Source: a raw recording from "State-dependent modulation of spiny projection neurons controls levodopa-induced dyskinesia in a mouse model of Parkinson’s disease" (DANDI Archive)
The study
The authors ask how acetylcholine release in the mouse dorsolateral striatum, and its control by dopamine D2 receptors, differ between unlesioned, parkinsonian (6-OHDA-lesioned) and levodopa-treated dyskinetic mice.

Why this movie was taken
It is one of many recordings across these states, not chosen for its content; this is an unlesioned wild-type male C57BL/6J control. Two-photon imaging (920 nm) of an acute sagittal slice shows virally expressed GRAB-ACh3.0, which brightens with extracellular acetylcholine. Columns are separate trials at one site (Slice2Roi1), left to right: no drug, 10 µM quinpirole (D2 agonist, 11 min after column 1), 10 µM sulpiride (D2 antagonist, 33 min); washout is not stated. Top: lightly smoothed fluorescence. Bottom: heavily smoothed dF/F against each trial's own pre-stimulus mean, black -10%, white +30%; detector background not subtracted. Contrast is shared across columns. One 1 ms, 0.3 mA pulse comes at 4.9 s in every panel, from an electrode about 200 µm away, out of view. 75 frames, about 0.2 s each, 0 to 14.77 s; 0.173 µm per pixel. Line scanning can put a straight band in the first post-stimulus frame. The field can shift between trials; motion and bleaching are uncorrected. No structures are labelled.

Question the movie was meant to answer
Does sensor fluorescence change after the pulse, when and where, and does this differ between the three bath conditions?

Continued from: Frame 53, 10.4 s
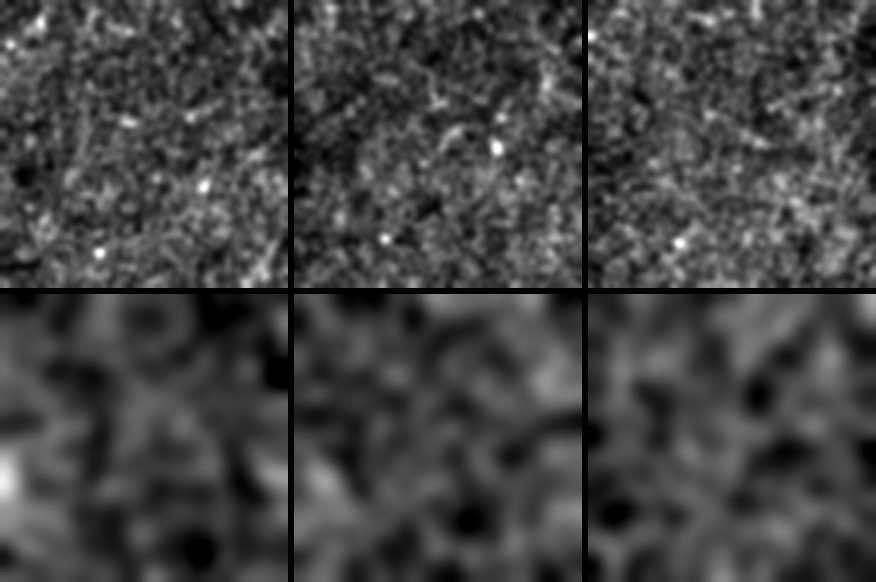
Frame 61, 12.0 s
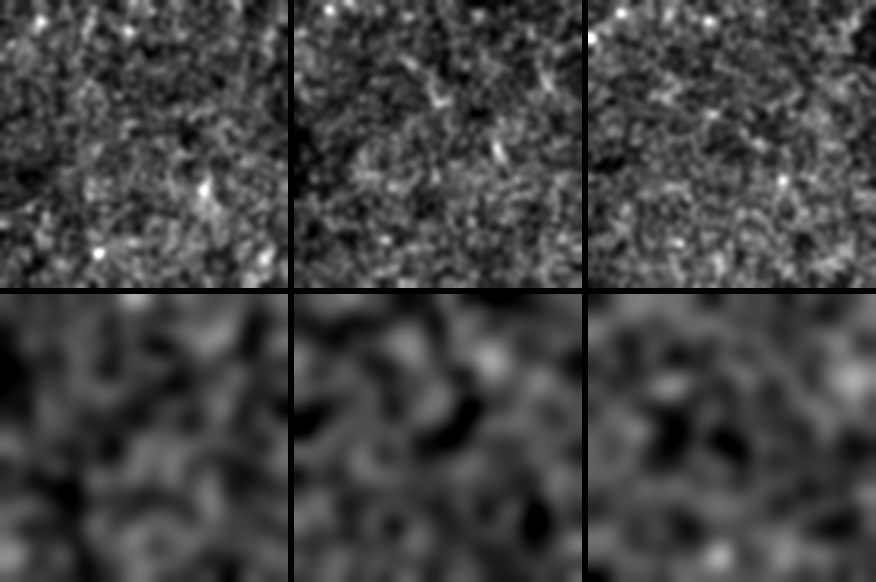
The neuropil stays at its unstimulated acetylcholine level through 12.0 s in all three conditions, about seven seconds after the pulse. The no-drug field average has slipped to roughly 1% below its starting level, gradually, which suggests bleaching or slow drift more than a cholinergic pause. The no-drug border patch was gone by 10.6 s, in keeping with noise. Under quinpirole, a broader modest dF/F patch at 11.0 s coincides with a clearer thin process, but the field average does not rise and the pattern does not persist, so noise explains it better than release.

Under sulpiride, one sensor-rich punctum looks more distinct from 11.0 s while the lower one looks fainter, yet both vary no more than photon noise predicts and neither shifts, so nothing points to a change of focus. The pair matches, slightly displaced, the pair seen without drug. These two trials therefore sample much of the same membrane, which makes their different responses to the pulse easier to compare.

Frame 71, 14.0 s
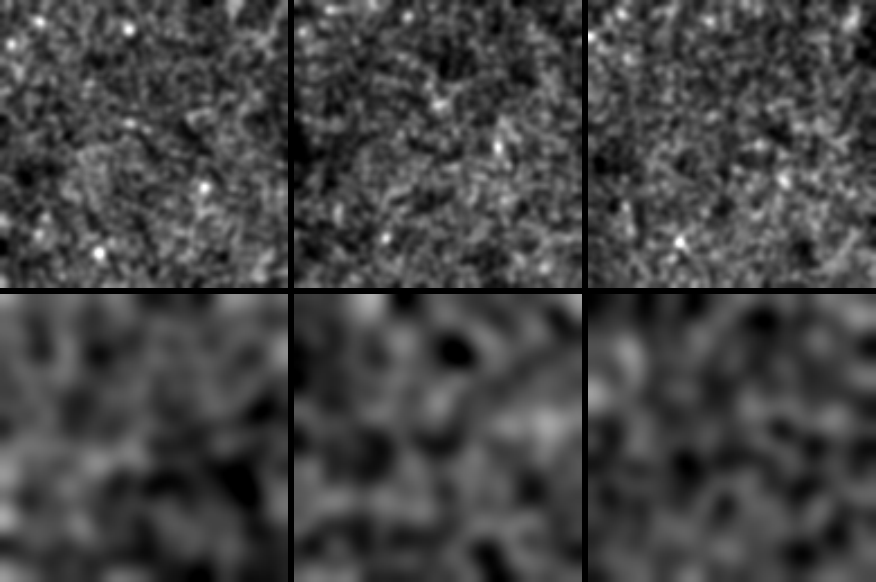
The neuropil stays at its unstimulated acetylcholine level to 14.0 s, about nine seconds after the pulse, with no coherent rise or abrupt dip in any condition. Under quinpirole, a modest dF/F patch at 13.4 s largely breaks up by 13.6 s, and the one at 14.0 s lies elsewhere; both are no stronger than noise.

Under sulpiride, the lower sensor-rich punctum dims and rebrightens repeatedly and is distinct beside its partner at 14.0 s, all within photon noise, so it need not mean moving membrane. Several puncta under quinpirole also form an arrangement resembling the other trials, but other structures differ, so that trial probably samples overlapping tissue at a slightly different depth. The release evoked under sulpiride covered most of the field, so a small change of depth alone would be unlikely to hide a response of that size under quinpirole; the smaller no-drug response is a less certain comparison.

Taken together, the pulse evoked a small, brief acetylcholine rise without drug, none detectable under quinpirole, and a larger two-phase rise under sulpiride. This is the order D2 restraint predicts, from one trial each.

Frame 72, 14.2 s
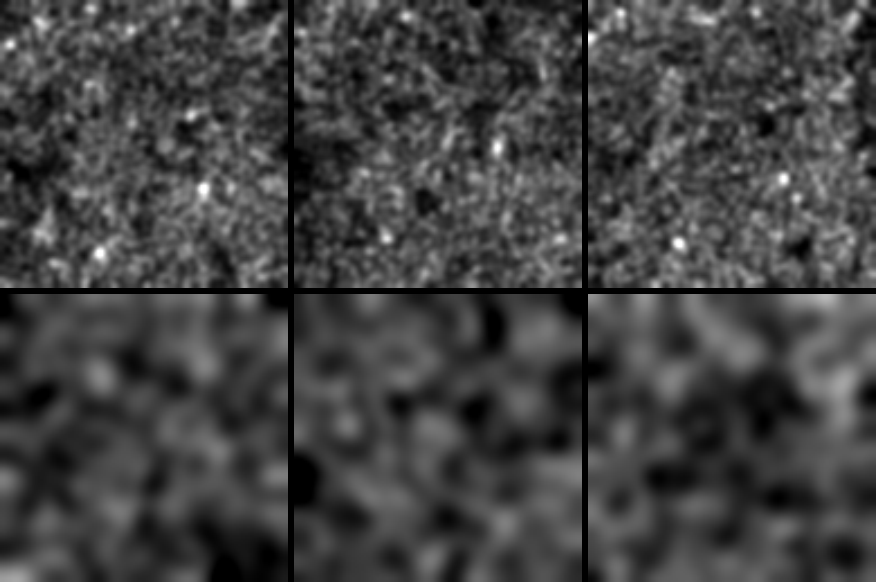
The neuropil stays at its unstimulated acetylcholine level more than nine seconds after the pulse, with no coherent rise in any condition. Under quinpirole, the modest dF/F patch at 14.0 s has lost most of its strength and its shape by 14.2 s; it never rose clear of noise, so it is not evidence of varicosity release. Under sulpiride, weak elevations lie toward one side of the field with below-baseline patches beside them. They are no stronger than flicker and add nothing to the evoked response seen after the pulse.

The tissue itself holds still over this interval: paired sensor-rich puncta persist without drug and under sulpiride, as does the elongated punctum under quinpirole. A small dark gap under sulpiride also keeps its place, perhaps a process or cell part lacking sensor. With structure fixed while dF/F rearranges, photon noise explains the changes better than tissue shift or transmitter release.

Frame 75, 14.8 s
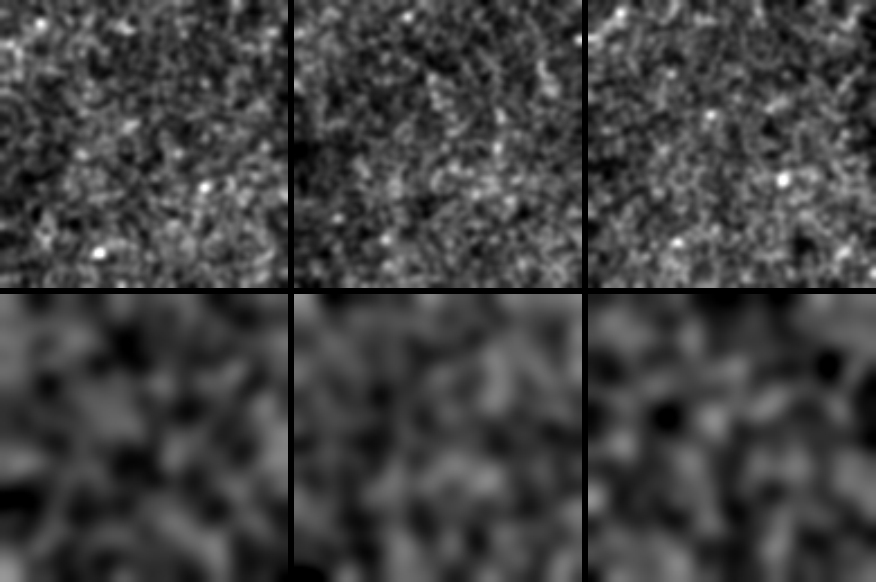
The neuropil ends the recording at or close to its unstimulated acetylcholine level in all three conditions, almost ten seconds after the pulse; the no-drug average is about 1% low, which fits slow bleaching or drift. Under quinpirole, a modest, broad dF/F elevation at 14.6 s weakens and rearranges by 14.8 s, and the sulpiride patches change position every frame. None rises clear of noise.

Under quinpirole, the elongated punctum is distinct at 14.2 and 14.6 s but dim at 14.4 and 14.8 s, and the dark gap under sulpiride is less obvious at 14.6 s. These changes are within photon noise and the structures keep their places, so they do not require membranes moving through focus.

The lasting result is the early one. The pulse released a little acetylcholine without drug and much more under sulpiride, where a second rise followed within a second, and quinpirole showed no detectable release. D2 receptors restraining evoked release would explain that order, but single trials and uncertain washout leave it suggestive.

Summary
In dorsolateral striatum, cholinergic interneuron axons release acetylcholine onto surrounding neuropil and acetylcholinesterase rapidly removes it. From other work, D2 receptors on these interneurons restrain firing and release, so quinpirole should strengthen the brake and sulpiride relieve it. GRAB-ACh3.0 here marks neuropil and several recurring puncta. Before the pulse, all three field averages stay at baseline, apart from a strong one-frame local patch under sulpiride at 2.0 s and a weaker one at 4.8 s.

At 5.0 s, the first frame after the pulse, field-average fluorescence rises by about 10.6% under sulpiride and 2.8% without drug; under quinpirole it does not change. By 5.2 s the rises are 4.1% and 2.2%. The sulpiride signal falls with a time constant near 0.1 s, then climbs again to a second peak at about 5.8 s (4.2% as a frame average). It nears baseline at 6.0 s, rises weakly at 6.4 s and settles by about 8 s. Two further one-frame patches appear under sulpiride at 8.4 and 8.6 s. All trials end close to baseline, the no-drug one about 1% low.

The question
Yes, fluorescence changes after the pulse in two of the three conditions. It rises in the first post-pulse frame, across most of the field scanned after release began. Under sulpiride the rise is about four times the no-drug rise and has one site, about 5 µm across, reaching 45%; even without that site the field rises by about 9%. The no-drug response lasts about two frames. Quinpirole shows none above noise.

The ordering, sulpiride above no drug above quinpirole, is what D2 restraint of release predicts. Each condition is a single trial, recorded in fixed order with unsettled washout, and the quinpirole trial was probably at a slightly different depth, so the drug effects are suggested and not established. Tonic acetylcholine cannot be compared.

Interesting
First, acetylcholine under sulpiride rises a second time, about 0.75 s after the first peak, too late for direct axon excitation. Interneurons firing again after a pause is a plausible cause: in slices, pauses caused by a neighbour's spike are often followed by faster firing (PMC7547109), and in behaving mice D2 blockade enhances the acetylcholine rebound (PMC9363114). The rise itself is fairly certain, its cause is not. A similar late shoulder occurs in a drug-free recording from a lesioned mouse. Recording interneuron spikes with the sensor, and blocking nicotinic and GABA-A receptors, would test this.

Second, the brightest site at 5.0 s lies on membrane already faintly visible at rest and does not shift, so I favour intense local release over debris. Its loss within one frame matches the fast decay of the wider response. My confidence is moderate. An acetylcholine-insensitive sensor mutant and faster scanning would test it.

Third, three brief patches about 3 µm across (2.0, 8.4 and 8.6 s) stand above noise only under sulpiride. Spontaneous release from single varicosities, favoured by D2 blockade, is possible, as is bright material crossing focus. A drug-free recording from a lesioned mouse has similar patches, so they may not depend on the drug. My confidence is low. Tetrodotoxin, calcium-free solution and many trials per drug would separate these.

